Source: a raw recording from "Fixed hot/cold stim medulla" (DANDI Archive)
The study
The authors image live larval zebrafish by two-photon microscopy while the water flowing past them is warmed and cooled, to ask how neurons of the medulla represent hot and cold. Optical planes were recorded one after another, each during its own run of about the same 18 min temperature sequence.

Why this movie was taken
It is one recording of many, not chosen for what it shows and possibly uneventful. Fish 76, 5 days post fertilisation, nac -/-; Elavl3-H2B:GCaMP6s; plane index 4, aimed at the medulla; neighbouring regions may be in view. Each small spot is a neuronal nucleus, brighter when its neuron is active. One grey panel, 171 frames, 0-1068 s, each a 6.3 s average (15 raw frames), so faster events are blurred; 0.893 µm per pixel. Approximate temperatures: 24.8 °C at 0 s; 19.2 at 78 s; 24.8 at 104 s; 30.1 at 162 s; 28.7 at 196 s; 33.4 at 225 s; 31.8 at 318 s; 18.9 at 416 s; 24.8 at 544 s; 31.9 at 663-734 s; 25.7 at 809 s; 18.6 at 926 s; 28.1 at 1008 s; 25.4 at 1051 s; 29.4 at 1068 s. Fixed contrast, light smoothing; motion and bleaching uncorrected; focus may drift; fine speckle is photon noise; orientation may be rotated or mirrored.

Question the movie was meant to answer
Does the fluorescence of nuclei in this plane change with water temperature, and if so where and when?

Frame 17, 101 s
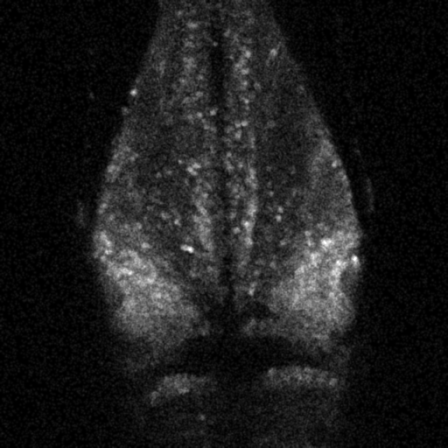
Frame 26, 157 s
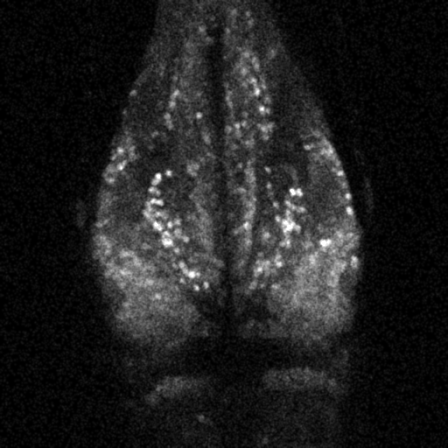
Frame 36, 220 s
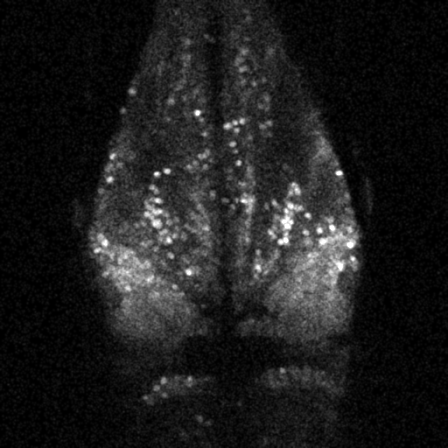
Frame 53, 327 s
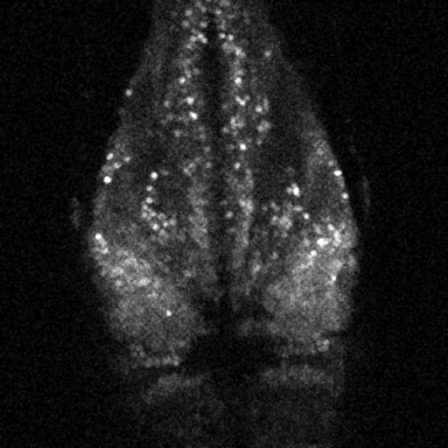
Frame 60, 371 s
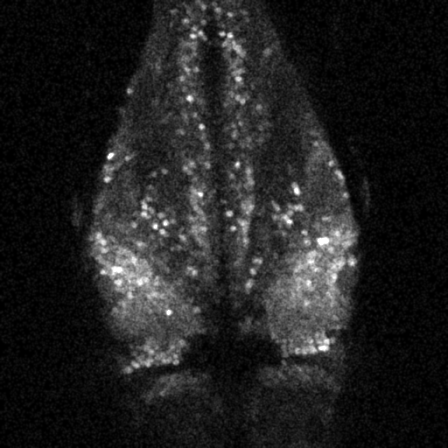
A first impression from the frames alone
A nuclear pair fires at the start of every rewarming from cold: a candidate cold-offset unit. Seen: the pair is bright at 101, 515 and 986 s, at the same place relative to the column each time. It is absent or weak in the heat frames and in most cold frames, and dark again by 119, 547 and 1005 s. The burst comes while the water is still cold or cool and precedes the lateral rewarming clusters (993-1005 s), so it marks the end of cooling and not a warm level. One member also fired near 465-477 s in steady cold, so selectivity is imperfect. Inference: rebound after release from cold-driven inhibition, or input from receptors sensitive to rising temperature. Either could tell the fish early that conditions are improving. There is no obvious mirror pair across the midline.

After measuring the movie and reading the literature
Hindbrain nucleus fires as cold water rewarms
In one young zebrafish, one hindbrain neuron fired its three strongest bursts during the three times cold water was warmed back through about 21-24 °C; it also fired less strongly in some cooling periods, so whether it senses warming or just mild coolness is unsettled.

The test that matters most for direction sensitivity came out against it. When parts of the recording were held out, B's activity was predicted best by temperature band alone (R² 0.21) and worse with a warming term added (0.11), even with sensor and indicator lags allowed. What follows is therefore a confirmed pattern with an unsettled cause.

Two touching nuclei do brighten in 3 of 3 rewarmings from cold, and across the plane only this spot beat 60 random time triplets. Focus drift is unlikely: at the same image shift B is dark in some frames and bright in others. Frame averaging blurs timing but cannot make three bursts in one nucleus.

The two are different cells. A is a cool/cold neuron, brighter in the steady cold (259) than in any rewarming (203-229). B is the selective one. Separated from A's light it reaches 147, 147 and 226 in the rewarmings and at most 95 at any other time. The burst at 465-478 s belongs to A.

For a link to warming: B's peaks are larger in 3 of 3 rewarmings than in 3 of 3 coolings, and at about 0.13 °C per second it gives 130 on warming and 49 on cooling. It ignores 4 of 4 warmings that start at 25 °C or above. Against: it reaches 89-94 during slow cooling at 809-926 s and 95 at the start of the recording. It also peaks 19-27 s into warming, after about 3 °C, which is not the very start. I favour a preference for about 20-24 °C with a possible warming boost; plain tuning with adaptation is almost as likely. Rebound from cold-driven inhibition is untested, and slow-cooling activity counts against it. Movement cannot be tested without a tail record.

Repeats are limited. In fish 71 eight nuclei pass a rewarming search where shifted controls average 0.13, but of 9 inspected only one, (141,305), has rewarming bursts at least 1.5 times everything else; several respond to heating too. In fish 85 three pass against 0.31, a second search found no excess, and of 4 inspected none beats its own cold-hold response. The pair was found in 0 of 3 other planes of fish 76, two of which change content during the run.

The dataset's paper could not be found. The nearest papers opened describe onset and offset thermal neurons in insects, so this is at most a new case of a known kind. Equal-speed ramps both ways, with tail recording, would decide it.

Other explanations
1. Pure intermediate-temperature tuning near 22 °C with adaptation or history, no direction. About 35%. For: best cross-validated model (0.21); B active during slow cooling through 25.7-21.6 °C. Against: equal-speed cooling gives 49 against 130; the 32-78 s cooling gives 19.
2. Cold-offset rebound after release from inhibition (first reader). About 10%. For: follows cold in 3 of 3; absent in 4 of 4 warmings from 25 °C or above. Against: active in slow cooling without release from cold; peaks 19-27 s after warming begins; not visibly below baseline in cold holds, though a fluorescence floor could hide that.
3. Movement or arousal at temperature changes. About 7%. No tail record, so not testable here. Against: no comparable bursts at 0 of 4 other warmings.
4. Focus drift. About 2%. Against: same-shift dark frames, stable local structure.
5. Light spillover from A. About 1%. Against: unmixing keeps B's three bursts and removes the 465-478 s one.

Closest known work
Nearest opened: PMC10624821 (passages): fly thermosensory projection neurons include ON and OFF responders firing only at the onset or offset of a thermal transient. Same: transient signals of temperature change. Differs: insect; the detailed TPN-III cells respond to heating and cooling, largely independent of baseline temperature, whereas B depends on a cool range.
PMC4843090 (passages): cockroach cold-receptor signals are split into ON, OFF and ON-OFF projection neurons, with inhibition from cold receptors proposed to make warm cells. Same: the mechanism the first reader suggested. Differs: insect, not described as limited to release from cold.
PMC9946826 (passages): transient and sustained cool/warm neurons in mouse cortex; no rewarming cells in the passages read.
PMC9831669 (abstract opening only): inhibitory spinal neurons tune cold sensitivity in mice.
PMC13121368 (passages) only cites Palieri et al. 2024 on zebrafish preoptic thermal navigation; that paper (PMC10849091) was unavailable. Two more papers tried by remembered id were unavailable.
Left as possibly new: one, perhaps two, vertebrate hindbrain nuclei whose largest responses fall in the rewarming phase within a cool band.

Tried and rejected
- Focus or motion artefact: same-shift dark frames, stable structure.
- A and B as one unit: separate traces and unmixing.
- Pure rate-of-change or pure cold coding for B: in-sample R² 0.09 and 0.23 at most.
- Direction sensitivity as established: rejected, held-out prediction was worse with a warming term, with lags of 0-20 s allowed.
- Circular-shift test of B (+50.7 against -53.6 at best): describes timing only, since B was chosen for looking this way.
- Mirror partner: none, best r = 0.25.
- Third neighbour C (178,245): weaker, partly B's light, not counted.

